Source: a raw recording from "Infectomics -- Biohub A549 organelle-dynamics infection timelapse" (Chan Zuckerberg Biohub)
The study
Live A549 human lung adenocarcinoma cells carrying fluorescent reporters are imaged in 3D over time on Mantis, a combined label-free and light-sheet microscope, to build a collection on organelle dynamics during infection. With this marker, 45 fields were filmed with dengue virus at MOI 5 and 9 uninfected.

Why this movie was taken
It is one dengue field, from well A4, not selected for what it shows. Left panel: fluorescence, green = TOMM20 (mitochondria), magenta = pAL40 (viral infection reporter). The record does not explain how pAL40 works; from general knowledge, flavivirus sensors of this kind are anchored in the endoplasmic reticulum and move into the nucleus once cut by the viral protease. Right panel: label-free phase of the same field, one plane. 67 frames, 30 min apart, from 4 h to 37 h after infection (taking the archive's 'hours post perturbation' as the first frame); 0.227 µm per pixel. Fluorescence is a projection that may miss part of the cell depth, shown with gamma 0.7 and fixed contrast; the brightest parts can saturate. Bleaching, drift and focus are not corrected. Fields of one well may overlap.

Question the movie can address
Do the infection reporter, the mitochondria and the cells' appearance change over these hours, and if so, when and in which cells?

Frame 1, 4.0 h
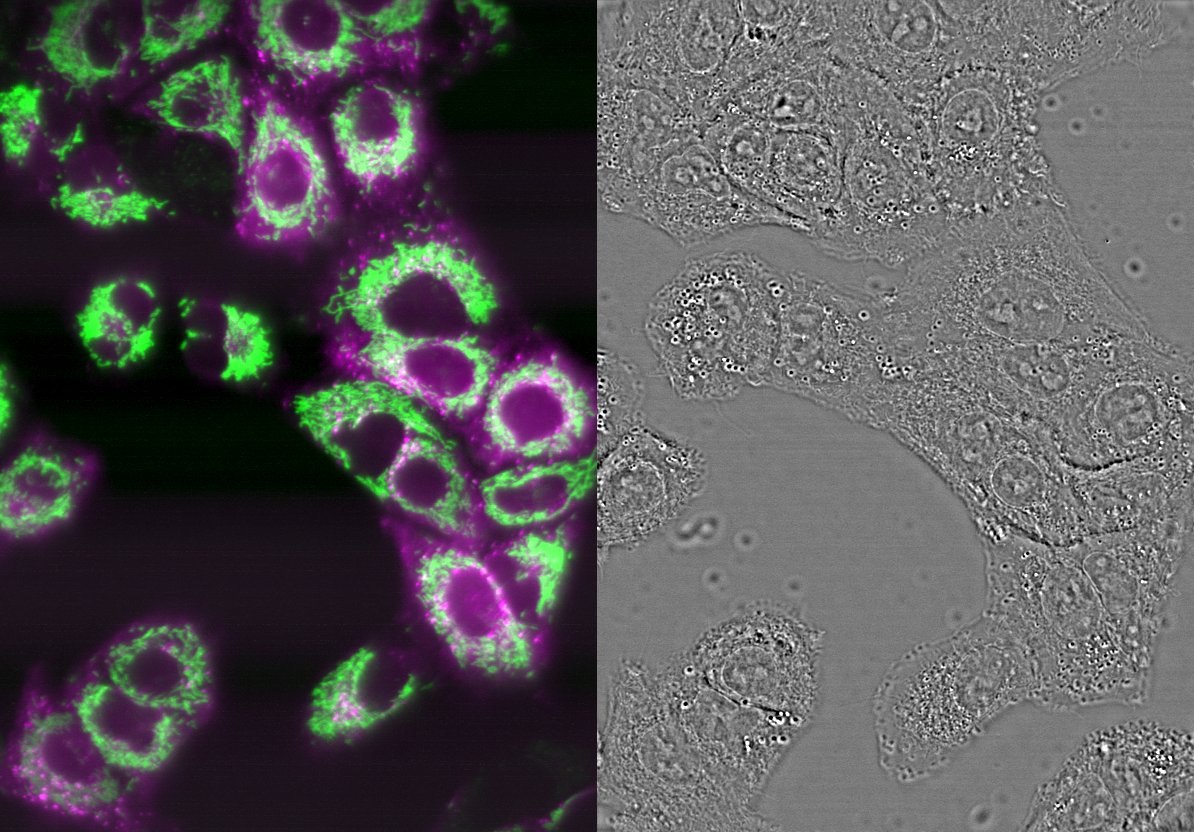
These A549 lung epithelial cells are dengue hosts at the start of infection. Dengue enters by endocytosis, and its RNA genome is translated at the endoplasmic reticulum into a polyprotein that the viral NS2B-NS3 protease helps cut; replication then occupies remodelled ER membranes. TOMM20, in the outer mitochondrial membrane, shows whether the mitochondria, which supply ATP and host antiviral MAVS signalling, keep their shape as this proceeds. If pAL40 works like similar sensors, protease cleavage would free it from the ER to enter the nucleus.

At 4 h the cells look healthy. They spread in cohesive islands with free edges, and phase shows smooth nuclear outlines, nucleoli and refractile granules, probably lipid droplets or vesicles. Mitochondria form dense, mostly filamentous networks around the nuclei, in some cells gathered to one side. Reporter level varies widely between cells: it lies in the cytoplasm and in puncta, yet several nuclei already carry clear signal, a few as strongly as their cytoplasm. So early after infection, this is more likely baseline leakage, differing expression or ER projected over the nucleus than cleavage, though one frame cannot exclude cleavage. A later rise in nuclear relative to cytoplasmic signal within the same cell will therefore be the informative change.

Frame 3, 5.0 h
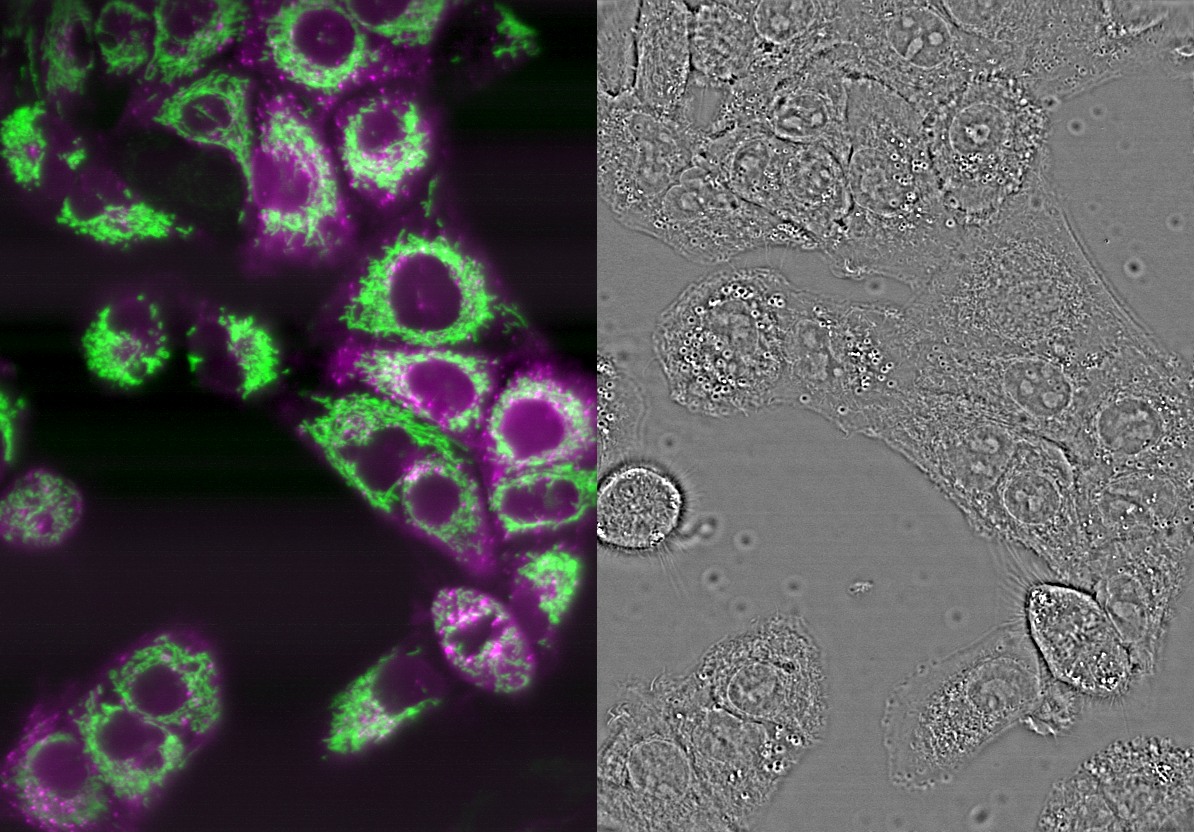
The cells are still cycling, and mitosis is probably the main change in this hour. A cell at the upper-left edge of the island was round at 4.5 h, and by 5.0 h two closely apposed cells lie in its place, most likely its daughters. Two others, spread at 4.5 h, have rounded by 5.0 h: one isolated at the left edge and one low in the island. Both keep thin retraction fibres, and their mitochondria no longer ring a clear nucleus but are scattered through the cell. This fits mitotic entry, with weakened adhesion and nuclear envelope breakdown; early death is less likely but not excluded until they divide or respread.

The lower cell had one of the strongest nuclear reporter signals, and that smooth nuclear pool is now gone, replaced by patches. Mitosis can therefore redistribute pAL40 without infection. Elsewhere, nuclear reporter shows no clear rise and the mitochondria stay largely filamentous, shifting around their nuclei without obvious fragmentation.

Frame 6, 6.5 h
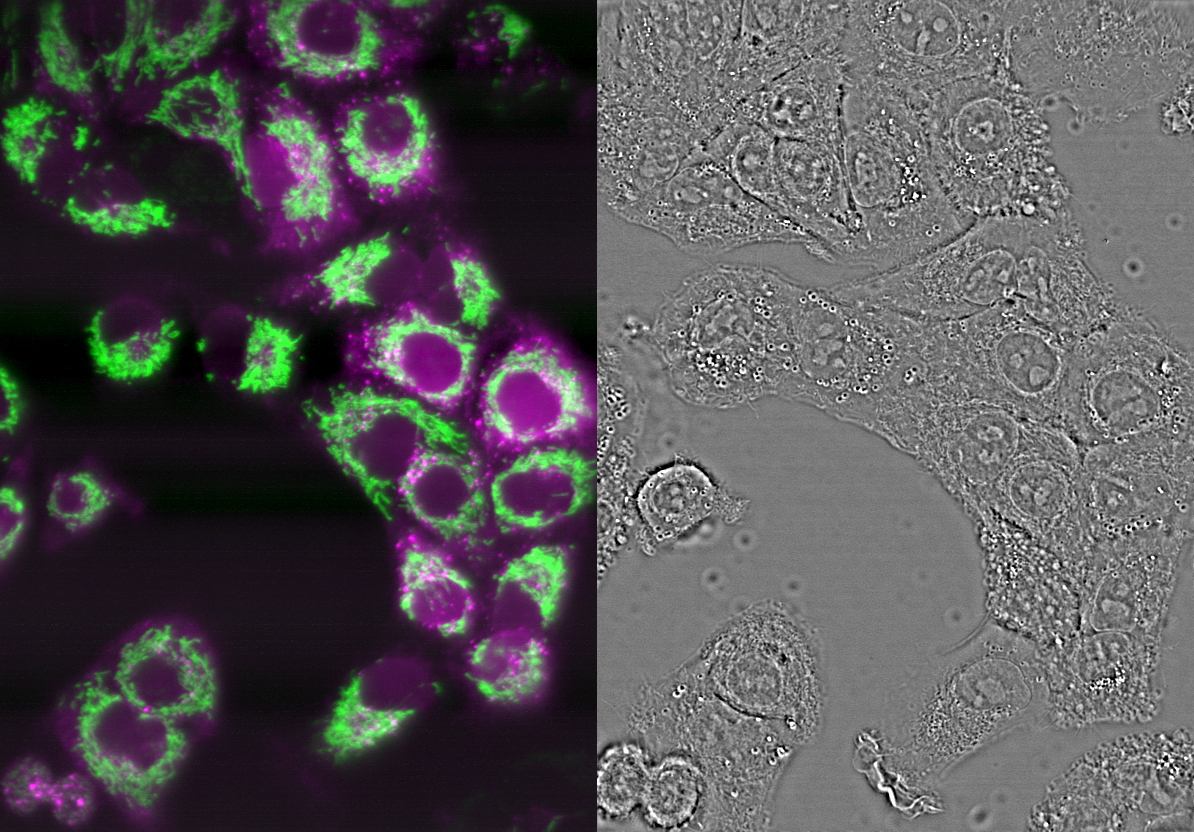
Mitosis, not death, explains the rounding: both cells that were round at 5.0 h had become pairs by 5.5 h. Two more cells followed. The large spread cell in mid-island rounded at 5.5 h and was two flattening daughters by 6.0 h, while the lower-left cell rounded at 6.0 h and is now a still-rounded touching pair. Whether or not virus has entered, these cells complete division and most daughters readhere within about an hour; the isolated left-edge pair is slower and remains compact.

Mitochondria were short and scattered in the mid-island cell while it was round, then filamentous again in its daughters, consistent with the reversible fission known from mitosis in other cells.

The lower daughters regain nuclear reporter by 6.0–6.5 h. Since their mother had strong nuclear signal, this is probably re-import of an existing pool after the envelope reforms, not new cleavage. Non-dividing neighbours show no clear nuclear rise or mitochondrial fragmentation, so no infection response is evident yet.

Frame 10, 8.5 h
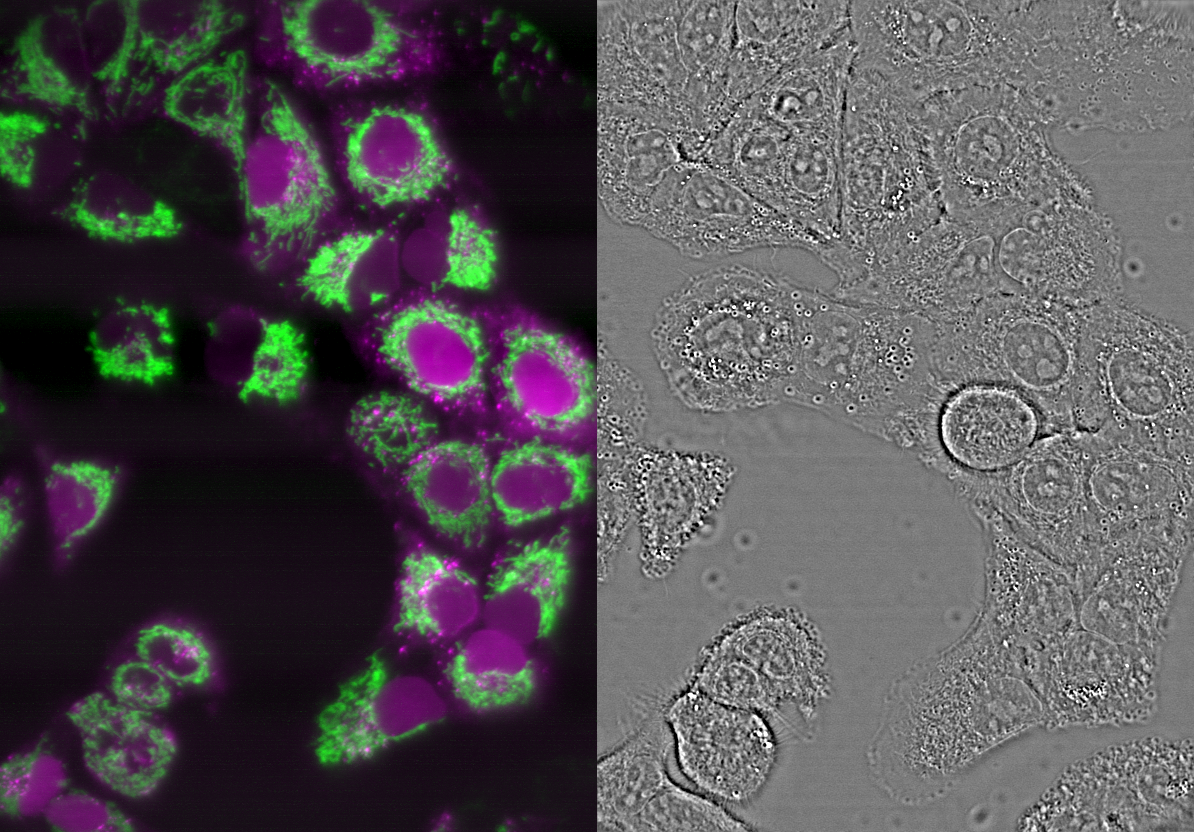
The reporter is now shifting from cytoplasm to nucleus in several interphase cells, the first change that fits viral protease activity. In the two strongly expressing neighbours at the right of the island, nuclear pAL40 was just over half the perinuclear level at 4 h, drew level around 7.5 h and is about 1.7 times higher by 8.5 h, while perinuclear signal and puncta fade. The elongated cell above shows the same shift, its diffuse cytoplasmic signal dropping as its nucleus brightens, and its round neighbour follows more weakly. Opposite changes in the two compartments argue for release and import over rising expression alone. In uninfected fields filmed in parallel the reporter stays mainly perinuclear over these hours, so baseline drift does not explain the shift. Dimmer cells change little.

Mitosis continues alongside: one lower-left cell rounds at 7.5 h, divides by 8.0 h and is respreading by 8.5 h, when its neighbour and a mid-island cell have rounded. The isolated left-edge cell, a late respreader, has flattened too. Interphase mitochondria remain filamentous, so any protease activity precedes visible mitochondrial change.

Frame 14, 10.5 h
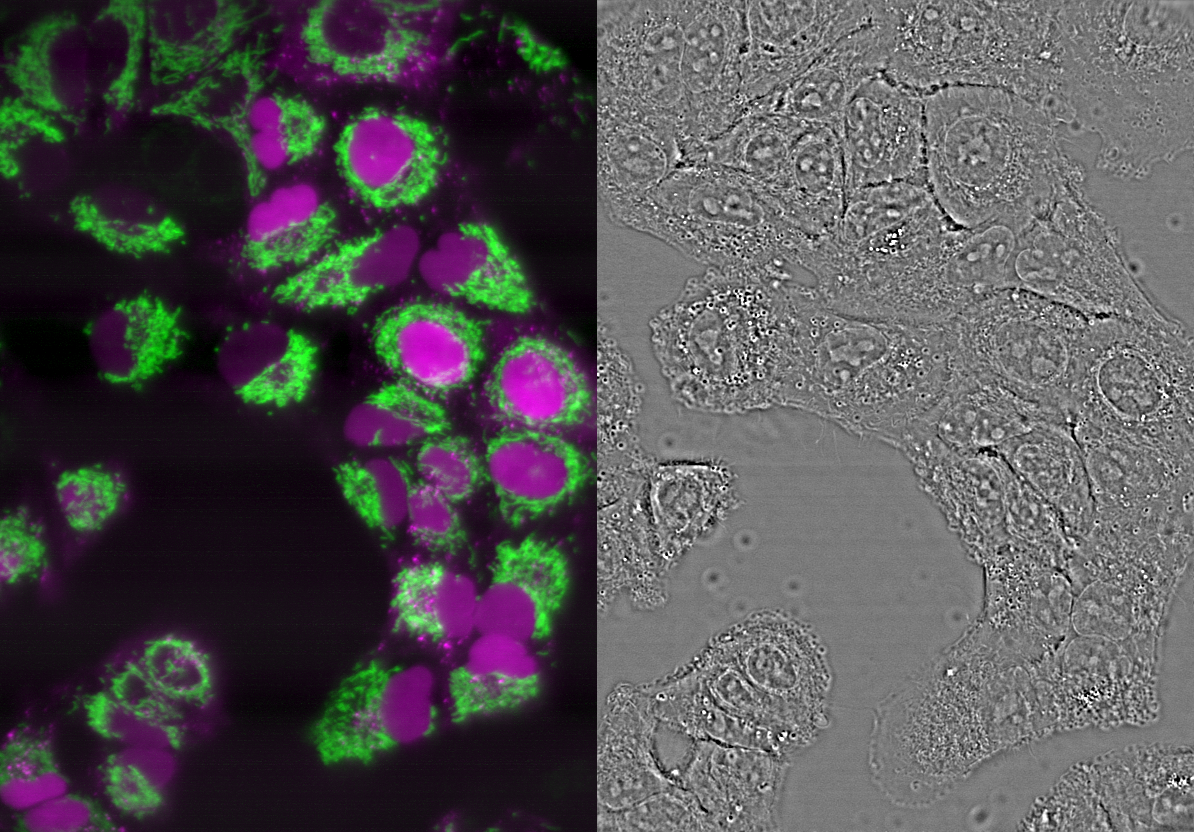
Nuclear enrichment of the reporter is spreading beyond the strongest expressers, as expected if protease-released pAL40 keeps accumulating; uninfected cells filmed in parallel show no such build-up. The round cell beside the elongated one stays in interphase while its nuclear signal climbs steadily, and the oval cell below the two bright neighbours also brightens: by 10.0 h both nuclei are about 2.7 times brighter than their surroundings, against parity or just above it at 8.0 h. The two bright neighbours remain strongly nuclear, with fewer surrounding puncta. Cells with faint reporter stay faint, so low expression may hide infection.

The elongated cell, still in interphase at 8.5 h, is cleaving by 9.0 h. Its daughters show nuclear signal by 9.5 h that strengthens through 10.5 h, probably re-import of the inherited pool into smaller nuclei, perhaps with new release.

The mid-island cell divided by 9.0 h and its neighbour, round at 9.5 h, by 10.0 h, so entry into mitosis is not blocked. Several daughter nuclei look lobed, possibly from uneven reassembly after mitosis. Their mitochondria return to networks, and interphase networks remain intact.

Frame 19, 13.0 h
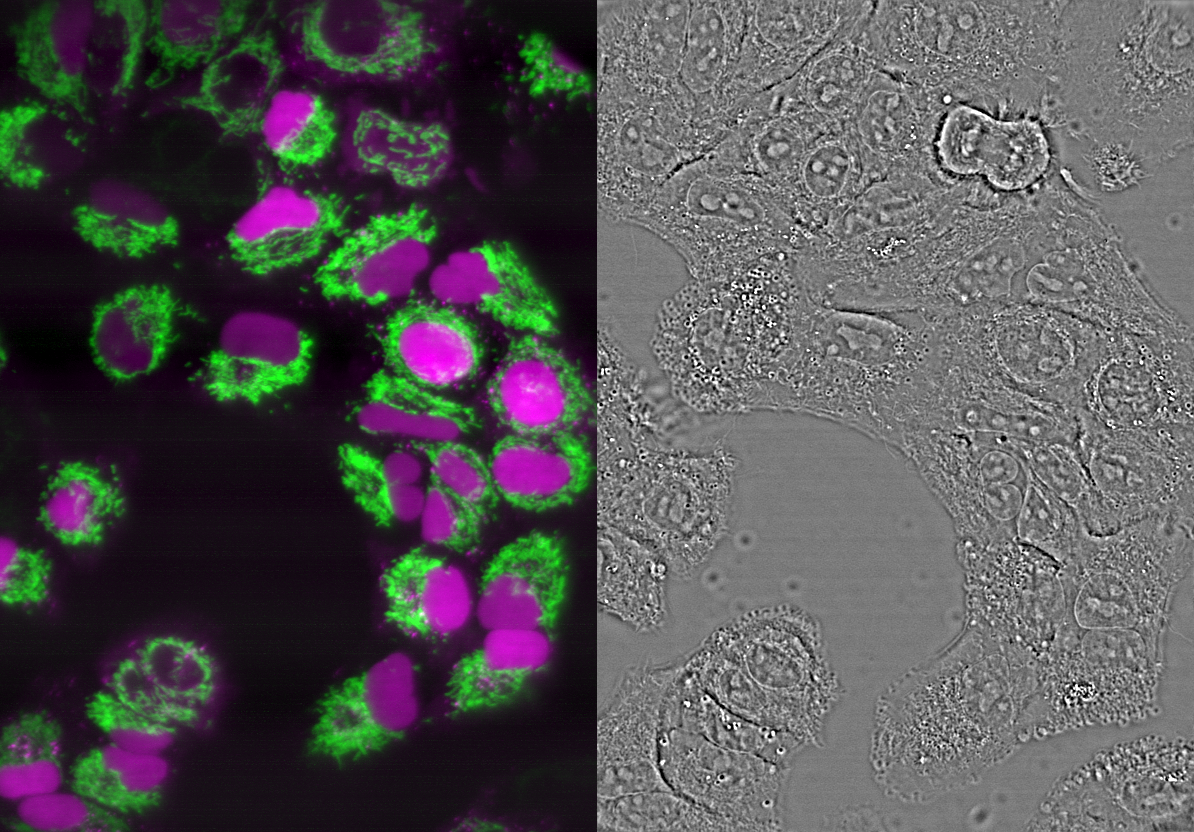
Nuclear accumulation of pAL40 continues, but it does not stop cells from dividing. The round cell whose nuclear signal had been climbing is still in interphase at 12.5 h, and by 13.0 h it has rounded and is cleaving. Its bright nuclear pool is gone, leaving weak, dispersed signal, as expected when nuclear envelope breakdown frees soluble protein into a cell-wide volume. Its mitochondria lie as thin threads, many along the cortex, so they are less fragmented than those of the earlier mid-island mitosis.

In the lower island, one non-dividing cell gains nuclear reporter as its surrounding puncta fade, the pattern expected from release and import. Several recent daughters also brighten. Because uninfected nuclei do not fill in this way, release in response to infection is now a better explanation than baseline import. The left-edge cell is a less reliable case: its nucleus fades while it is drawn up at 10.5–11.5 h, then brightens abruptly when it spreads at 12.0 h. Much of that jump is probably the nucleus moving back into the imaged depth, though its signal also ends higher than at 10.0 h. Interphase mitochondria remain networked, and phase shows no obvious cell damage.

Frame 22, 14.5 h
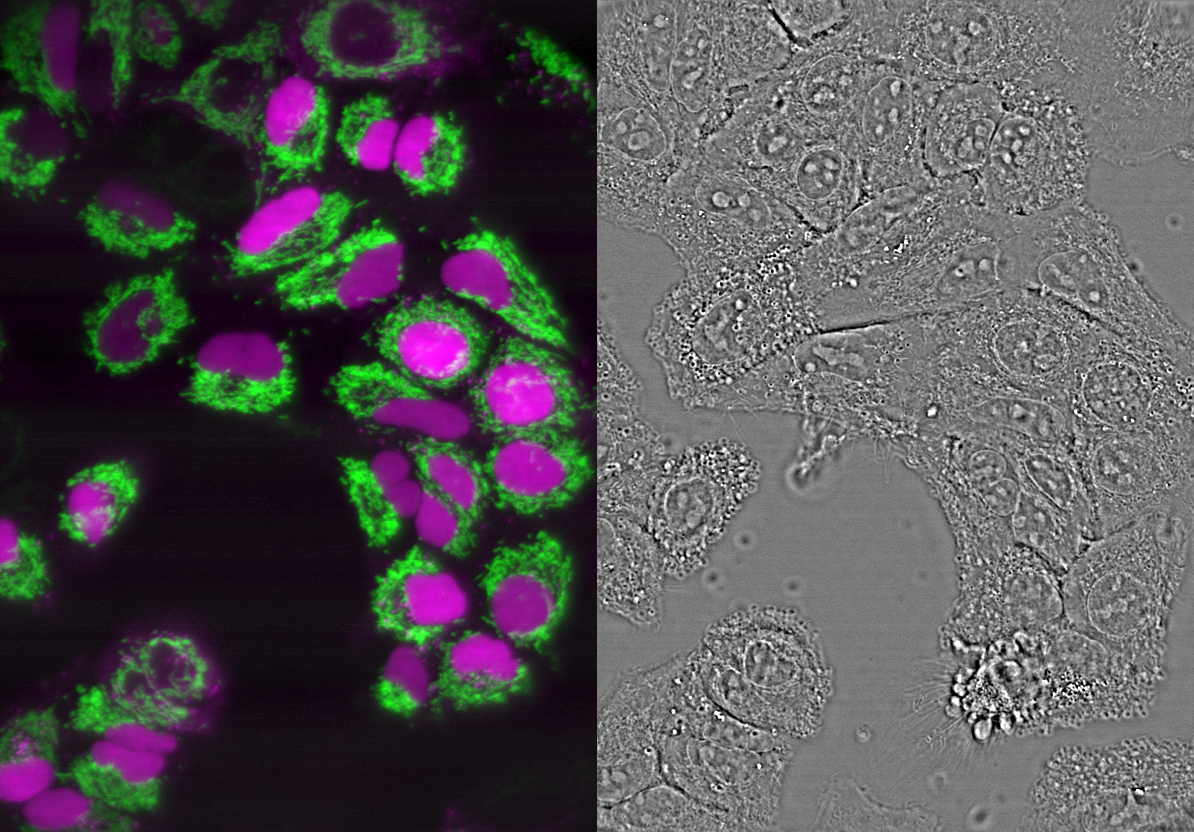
Two separate processes dominate: rapid recovery from mitosis, and what looks like the first cell in distress. The cell cleaving at 13.0 h has separated by 13.5 h into two daughters, whose small nuclei already hold strong reporter. They are flattening with networked mitochondria by 14.0–14.5 h. Refilling within 30 min fits re-import of the mother's dispersed pool and shows that much of pAL40 in this cell was soluble, not ER-anchored; it is not evidence of new cleavage.

At the lower edge of the island, a spread interphase cell collapses between 14.0 and 14.5 h. It blebs vigorously, leaves retraction fibres, and its mitochondria pack into a small cluster. Reporter stays in a smooth, shrunken nucleus, so the envelope is probably intact, unlike in the mitotic cells. Early apoptosis is likely, but transient blebbing remains possible. Its nuclear signal was only moderate, so the cause could be infection or unrelated stress. Elsewhere, including the strongest expressers, mitochondria remain networked and nuclear signal changes little.

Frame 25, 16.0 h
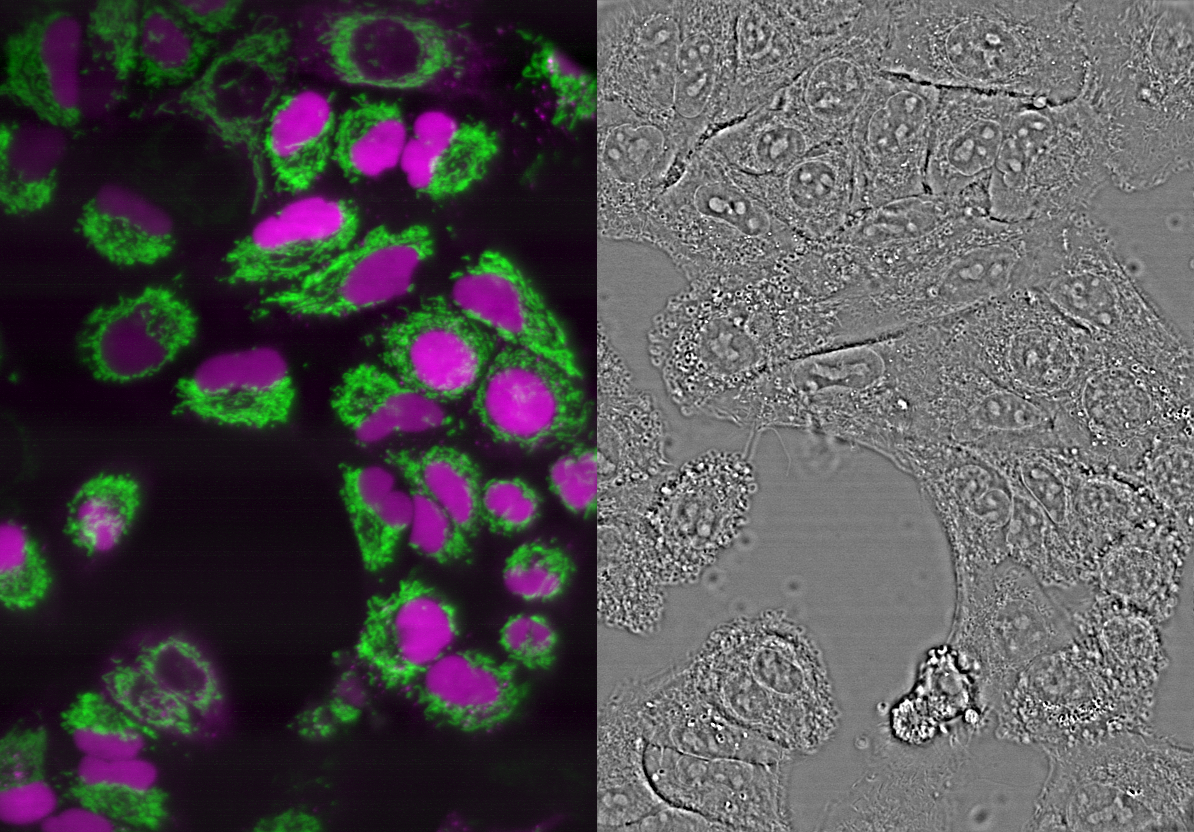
Death and division now proceed side by side. The collapsed cell at the lower island edge did not recover: blebbing persists, it shrinks to a compact body, and by 15.0-15.5 h it loses most of its nuclear reporter, while its mitochondria become a few blurred clumps. This strengthens the case for apoptosis over transient blebbing. The reporter loss probably means the nuclear envelope or plasma membrane has become leaky, though the cell may also have lifted partly out of the imaged depth. Its cause remains unknown.

The oval cell below the two bright neighbours, whose nuclear pAL40 had been climbing, divides: its nucleus dims and indents at 15.0 h, it is cleaving with dispersed reporter at 15.5 h, and both daughters have nuclear signal by 16.0 h. The cell below it goes from round at 15.5 h to two daughters with refilled nuclei at 16.0 h. High nuclear reporter again fails to block mitosis, and such rapid refilling fits re-import. The two bright neighbours hold steady, and interphase mitochondria stay networked.

